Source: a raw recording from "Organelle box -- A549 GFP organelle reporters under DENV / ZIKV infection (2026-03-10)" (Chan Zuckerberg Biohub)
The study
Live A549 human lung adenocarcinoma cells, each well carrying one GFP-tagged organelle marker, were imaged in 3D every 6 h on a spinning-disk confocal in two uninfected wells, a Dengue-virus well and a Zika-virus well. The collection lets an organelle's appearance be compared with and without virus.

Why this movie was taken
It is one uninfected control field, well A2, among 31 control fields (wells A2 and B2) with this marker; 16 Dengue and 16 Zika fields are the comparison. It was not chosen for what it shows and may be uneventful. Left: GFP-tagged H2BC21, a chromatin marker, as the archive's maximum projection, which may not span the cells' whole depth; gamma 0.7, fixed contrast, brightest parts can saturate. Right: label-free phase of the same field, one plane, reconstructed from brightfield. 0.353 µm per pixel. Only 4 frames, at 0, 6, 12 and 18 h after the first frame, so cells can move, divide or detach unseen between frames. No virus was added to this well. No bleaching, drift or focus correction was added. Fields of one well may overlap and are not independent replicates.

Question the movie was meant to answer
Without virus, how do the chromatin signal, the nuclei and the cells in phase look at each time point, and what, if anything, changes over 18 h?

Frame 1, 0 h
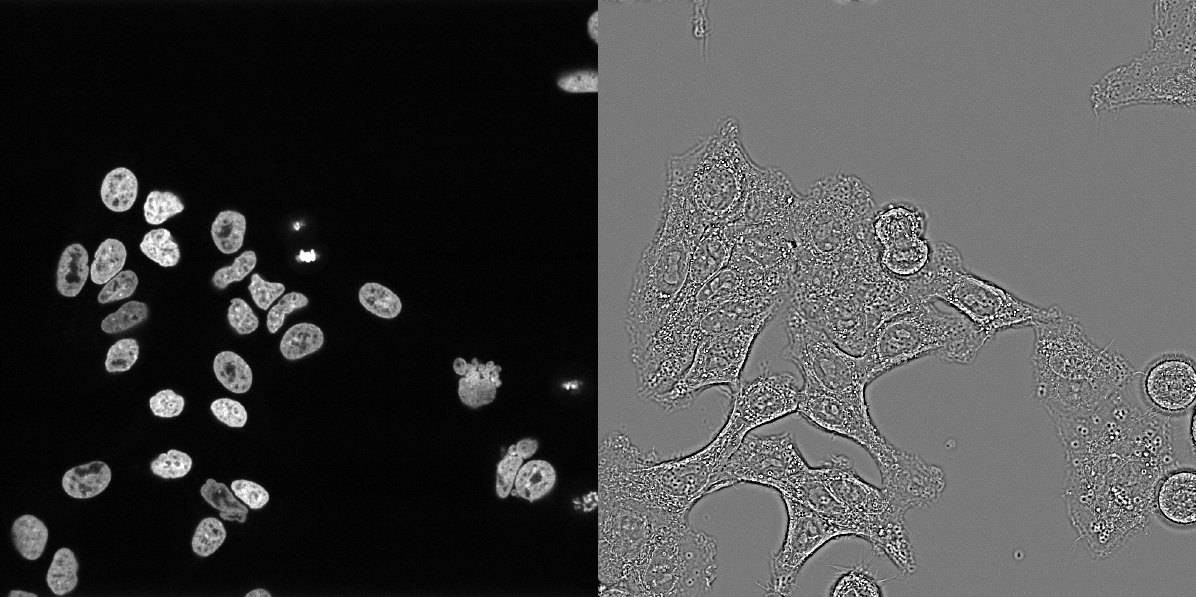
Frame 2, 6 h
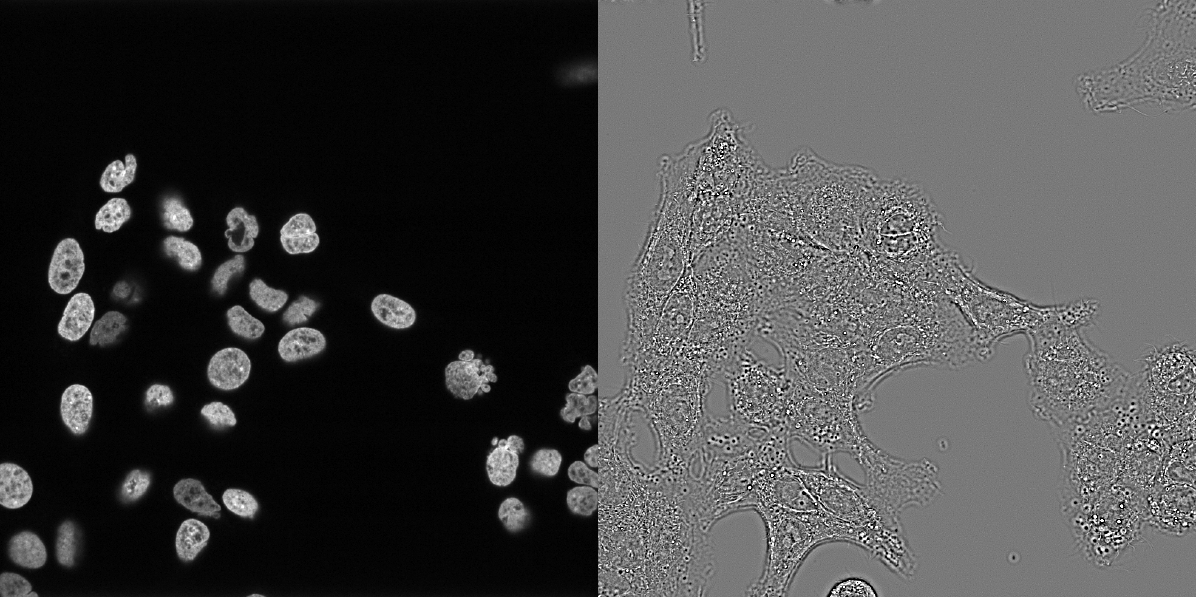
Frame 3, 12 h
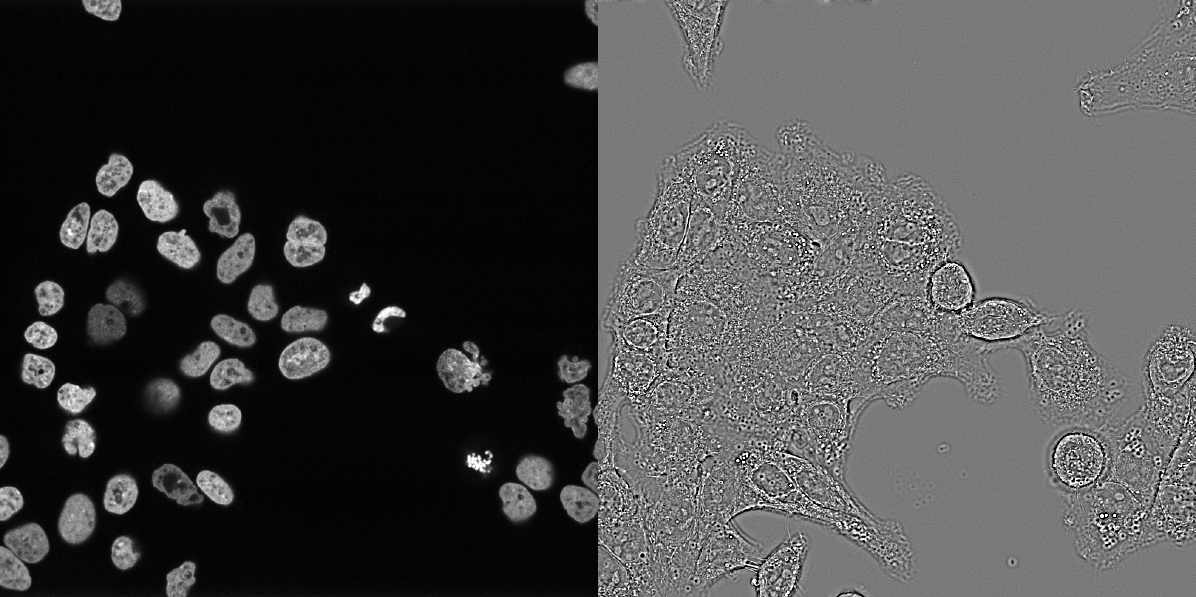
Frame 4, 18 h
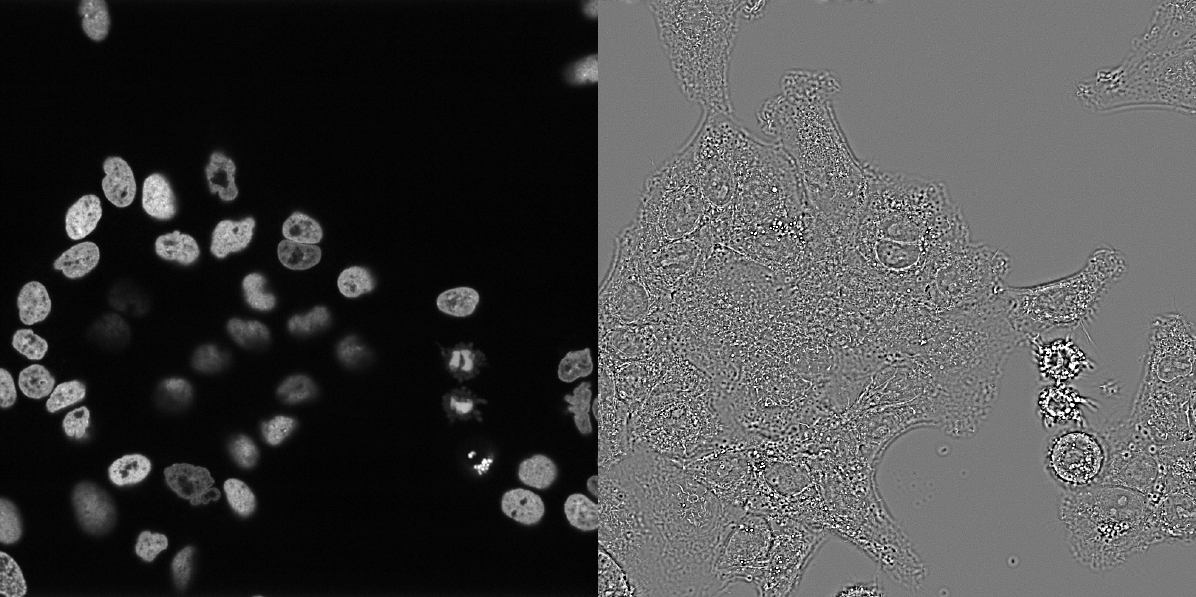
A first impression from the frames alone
Multilobed nucleus persists for at least 12 h, then two adjacent cells bleb at the same time in its place. The lobed nucleus stays in a spread cell for three frames. At 18 h its place holds two similarly sized, strongly blebbing cells, each with a dense chromatin mass inside a histone haze. Their matching stage and alignment suggest sisters dying together soon after a division, which would make mitosis the point at which the tolerated defect became lethal. Alternatives are one cell fragmenting in two, a blebbing but live telophase or cytokinesis, or the two cells being newcomers. The replacement is seen; the division and death are inferred.

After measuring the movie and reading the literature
Lobed-nucleus cell gives way to two dying-looking cells
In one untreated culture, a lung cancer cell with a lobed nucleus stayed flat for at least 12 hours, and six hours later two touching, shrunken, blebbing bodies that look like dying cells stood in its place; they may be its daughters, but no division was filmed.

The claim rests on one event in one of six movies, and its key step, a division, was not filmed. There is no death reporter, and no z-stack or later frame to test it.

A flat cell right of the island carries a nucleus made of one large body and a cluster of small lobes. It looks alike at 0, 6 and 12 h (229-241 um2; GFP 168k to 155k), so the cell tolerated it for at least 12 h. At 18 h it is gone, and two touching, shrunken bodies about 16 um apart take its place. GFP between them falls almost to background, so they are two bodies in the projection.

Are they dying or dividing? In phase, 30% of their pixels are extreme, against 3-11% in mitotic and telophase cells. GFP also spreads off the chromatin: at 4-6 px it is 10-11% of chromatin level, against 0.2-2.4% in seven mitotic or telophase readings. A measurement that cuts the other way is that two out-of-focus nuclei reach 7-15%, so blur can mimic that ratio. The pair's edges are sharp and its haze has the shape of blebs, so I favour dying at about 85%.

Are they sisters? A telophase pair next door at 12 h matches two ordinary 18 h nuclei of equal GFP (85k, 87k), leaving the lobed cell as the simplest parent. The pair's GFP sums to only 0.6 of the parent's, shares are unequal, and three chromatin masses are visible; these fit fragmentation too. Division followed by death of both products is my choice at 55-60%. Fragmentation (15%), mixed parentage (12%), newcomers (10%) and live cytokinesis (5-8%) remain. That mitosis made the defect lethal is untested.

The maximum projection can overlay chromatin, lose depth and lower the GFP sum, and could make two masses of one ring; the single phase plane cannot exclude a bridge. Neither would create two blebbing bodies. No averaging was used, but four frames at 6 h can hide a departure and an arrival.

None of five other movies repeats it. By eye, about four of six irregular nuclei in the main movie were intact at 18 h, so lobing did not usually precede visible death here.

Raised death among daughters of untreated micronucleated HeLa cells and correlated sister death in drug-treated leukaemia cells (r = 0.54) are known. What is left is one possible A549 instance. Five-minute imaging with a caspase reporter would decide it.

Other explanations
1) The cell died without dividing and split into two bodies, about 15%: fits three masses and the GFP sum; against, two similar rounded bodies each with its own bleb fringe and a near-background GFP gap. 2) Mixed parentage, about 12%: four 18 h objects from three 12 h cells, so one telophase daughter could be a dying body and a smooth 18 h nucleus a product of the lobed cell; against, the two smooth nuclei match as sisters. 3) Newcomers while the lobed cell left or detached, about 10%: not excluded at 6 h sampling; against, spikes that look like attached retraction fibres. 4) Live blebbing cytokinesis, about 5-8%: against, shrunken phase-dense bodies and cytoplasmic GFP unlike the telophases measured. 5) Display or focus artefact, <2% for the event itself: both channels show it, unsaturated.

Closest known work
Nearest: PMC7502055 (opened, passages): HeLa H2B-GFP filmed up to 96 h. Same: micronucleated cells, untreated ones too, persist, divide, and die more, with a peak in daughter generations F1-F2; death in mitosis also raised. Differs: HeLa, dense sampling, many cells; passages read do not report paired sister death. PMC9968706 (opened, passages): micronucleated controls die 5% in F0, up to 25% in F1. PMC6303304 (opened, passages): MOLM-13 leukaemia cells in vincristine, sister time-to-death r = 0.54. PMC8656038 and PMC6721694: abstracts only, not opened. Left as new: only one unfilmed, possible A549 instance without added drug.

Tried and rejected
Live telophase: disfavoured, not excluded, by phase and cytoplasmic GFP. Cytoplasmic ratio as sole proof of histone leakage: dropped, since 2 of 2 blurred nuclei also score high near their edge. Chromatin symmetry as proof of sisters: two bars and a cup give no clear spindle geometry. GFP conservation as proof of parentage: too loose. Phase-correlation drift: high error, not used. Solidity screen for a lobed-nucleus death rate: not specific.

